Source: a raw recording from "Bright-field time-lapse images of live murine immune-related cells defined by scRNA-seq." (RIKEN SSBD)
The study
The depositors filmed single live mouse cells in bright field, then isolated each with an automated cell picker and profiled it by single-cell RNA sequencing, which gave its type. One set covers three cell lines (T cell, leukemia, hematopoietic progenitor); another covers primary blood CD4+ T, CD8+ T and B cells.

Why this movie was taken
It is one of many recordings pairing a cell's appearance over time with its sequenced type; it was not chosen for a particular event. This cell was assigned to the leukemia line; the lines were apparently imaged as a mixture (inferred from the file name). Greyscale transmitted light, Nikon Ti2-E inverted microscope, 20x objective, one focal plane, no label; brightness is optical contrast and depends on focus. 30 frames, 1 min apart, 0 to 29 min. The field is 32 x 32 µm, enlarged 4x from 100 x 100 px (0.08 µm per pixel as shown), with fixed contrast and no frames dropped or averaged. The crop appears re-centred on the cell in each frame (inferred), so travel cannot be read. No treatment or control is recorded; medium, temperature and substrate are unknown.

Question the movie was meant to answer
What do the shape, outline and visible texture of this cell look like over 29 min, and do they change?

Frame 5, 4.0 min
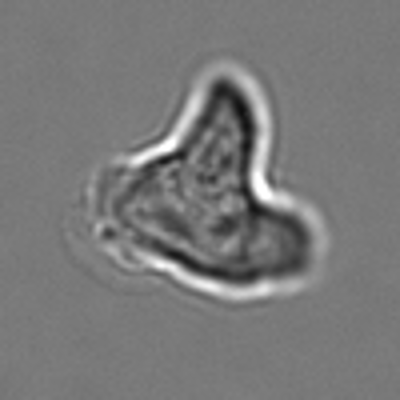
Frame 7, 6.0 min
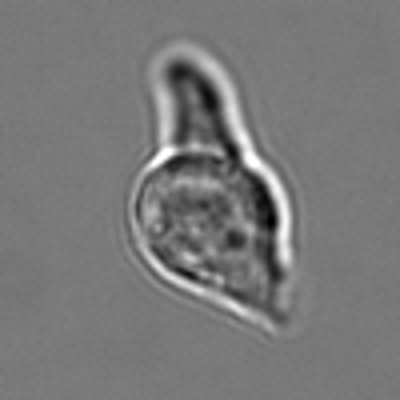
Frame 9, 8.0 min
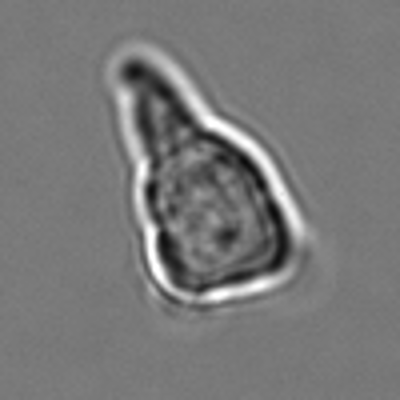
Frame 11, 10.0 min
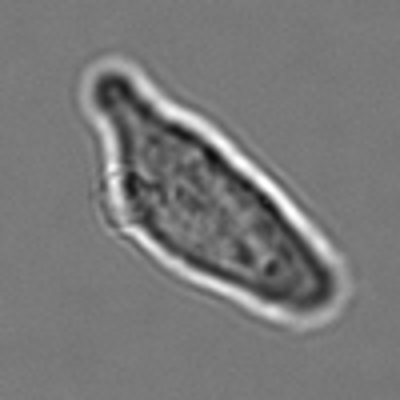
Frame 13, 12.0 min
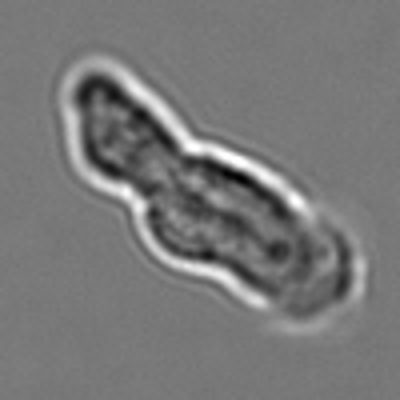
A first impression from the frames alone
Smooth, granule-poor flank lobes accompany or shortly precede all three fast runs. Smooth lobes bulge from a flank at 4 min, 9 min (large pale blister) and 24 min (thin-edged lobe beside a sharp notch). The notes place the three main runs at about 3-6, 10-12 and 24-27 min. Two lobes therefore come just before a run and one falls within it. A rise in cortical myosin tension could first push a bleb through weak cortex and then power forward movement, so the lobe would be an early sign of a contractile pulse. The counts are tiny. The 21 min lobe came before only slow movement, but by 22 min it had turned into a ragged sheet, so it may be a different kind of protrusion. The notes describe the lobes and runs separately and do not link them.

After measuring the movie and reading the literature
Side lobes do not reliably announce cell sprints
In one crawling mouse leukemia cell a side lobe accompanies each of three sprints (two of the three lobes at or before the start), but a fourth lobe was followed by none, the timing fits chance, and a second crawling leukemia cell did not show a clear link.

The link between lobes and runs did not pass the tests that can be made, and its proposed cause cannot be tested here. This polarised cell crawls with a long rear tail and a restless front. The first reader proposed that smooth flank lobes announce its three fast runs, perhaps as blebs driven by rising myosin tension.

The runs are real. Each frame is re-centred, yet the background texture registers between frames with negligible closure error, so travel can be rebuilt except for the first minute. The cell surges at 3-6, 10-12 and 24-27 min, peaking near 8-9 um/min against a median of 3. A round T-line cell stays within 0.8.

The lobes are visible but not one class. At 4 min the lobe is dark, close to the coming direction of travel, and appears after its run began: probably a leading pseudopod. At 9 min a pale, thin-edged blister sits on the rear flank and is almost gone a minute later, like a bleb. At 24 min a smaller pale lobe points sideways.

All 3 of 3 chosen lobes lie in or just before fast movement, but so do 15 of 28 frames (p = 0.13). Adding the similar 21 min lobe, followed by no run, gives 3 of 4 (p = 0.35); only 2 of 4 fast onsets follow a chosen lobe. Some evidence points the other way: mean speed over the next three minutes is nominally high (p = 0.016), also with the 2 and 21 min lobes added (0.046), though not over one minute (0.18), and none is corrected for post hoc choices. Speed rose after the 9 and 24 min lobes, not after 4. The 9 min blister also shifts the centroid and inflates the 9-10 step from about 2.2 to 4.0 um.

The only other motile movie, plate15_76, has lobes at 15, 16, 23 and 26 min. Two of 4 fall near fast steps (p = 0.78), and later speed is no higher than at random times (p 0.35-0.77). Yet speed did rise after 3 of the 4, and power was only 0.60, so a weak link is not excluded. Four further movies hardly move and cannot test it.

The best fit, in these two cells only, is familiar amoeboid behaviour: front and flanks keep changing, and the cell surges when its rear comes along. That rear release sets the timing is inference; actin, myosin and adhesion were not imaged, and one frame per minute is too slow for bleb growth. The nearest opened paper reports enhanced blebbing in the slow phases between runs of zebrafish cells; run-and-stop cycles are known in mouse T cells. The record reports nothing on this, and no source paper was found.

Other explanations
1. Run-tumble alternation: side lobes mark slow phases, which by definition precede runs, with no causal pulse (about 20%). For: 9, 24 min in the main cell and 15, 16 min in plate15_76 arise in slow phases; known in zebrafish (PMC5010735). Against: 4 min (main) and 23, 26 min (plate15_76) lie in fast phases; 21 min was followed by no run.
2. Lobe as an early sign of a myosin contractile pulse, as proposed (about 10%). For: the pale 9 min blister is bleb-like, gone in 1-2 min, and a run follows. Against: 4 min lobe dark, near the front and late; no excess in the replicate. The needed tests (myosin/actin reporters, ROCK or myosin inhibition, imaging every 2-5 s) cannot be run here; 1 min sampling is slower than bleb growth.
3. Artefact as the whole cause (about 5%). Re-centring and centroid shift by the lobe inflate the 9-10 step, but cannot make the three runs, because rear tip and crop also move. No averaging was applied; splicing and drift are ruled out by closure, apart from the unregistered first step. Single focal plane could change how pale a lobe looks.
4. Remaining about 5%: other. For the 4 min lobe alone, the new leading pseudopod is the likely reading (24 deg from travel).

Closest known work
Nearest: PMC5010735 (opened as keyword passages): zebrafish mesendoderm cells alternate runs with tumbles; blebbing is enhanced in tumbles. Same: lobes or blebs and slow/fast alternation on a minute scale. Differs: in vivo embryo cells, reporter-verified blebs, many cells; blebs mark tumbles, not a trigger. Left as new: only a possible rear-flank blister followed by a run in a leukemia-line cell, resting on 1 clear event.
PMC4328143 (opened as passages): contractility fluctuations and enlarging blebs precede a switch to stable-bleb motility; closest to the proposed mechanism, but a one-time polarisation with myosin imaged.
PMC11068741 (opened as passages): THP-1 monocytic leukemia cells in channels move with rear contraction and small front blebs; human, confined.
PMC9090490 (opened as passages): mouse cytotoxic T cells, run-and-stop with front widening plus uropod contraction about every 100 s and sideways extension in stop mode; 3D collagen, no bleb-run lag.
PMC9337749 (review, opened as passages): shape alone does not identify mechanism; whether blebs aid motility is open.
PMC12994749 and PMC4749172: seen in search results only, not opened.

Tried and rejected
Drift, stage motion or splicing as source of runs: rejected by registration and the still T-line cell. Lag tests with several windows, permutation, circular shifts and two speed measures: nominal only over 3 min. Automatic scores failed as lobe detectors: a protrusion score was zero at all three lobes; a pale-area score mainly follows front fans (13 um2 at 9 min, 68 at 14 min). For what it is worth the pale score correlates with speed two steps later in the main cell (rho 0.42) but not in plate15_76 (-0.17). So blind automatic scoring remains undone. A first mask of the 9 min blister removed too much (106 um2) and was replaced. The gain-8 view saturated and was not used. Limits: lobes scored by eye knowing the hypothesis; very few events; plate15_76 partly clipped, its rear bulb hand-tracked, and two adjacent registrations (5-6, 24-25 min-frames) weak and resting on multi-pair fitting. Corrected since the first draft: the 2 min lobe is followed by the first run, so it does not count against a link.

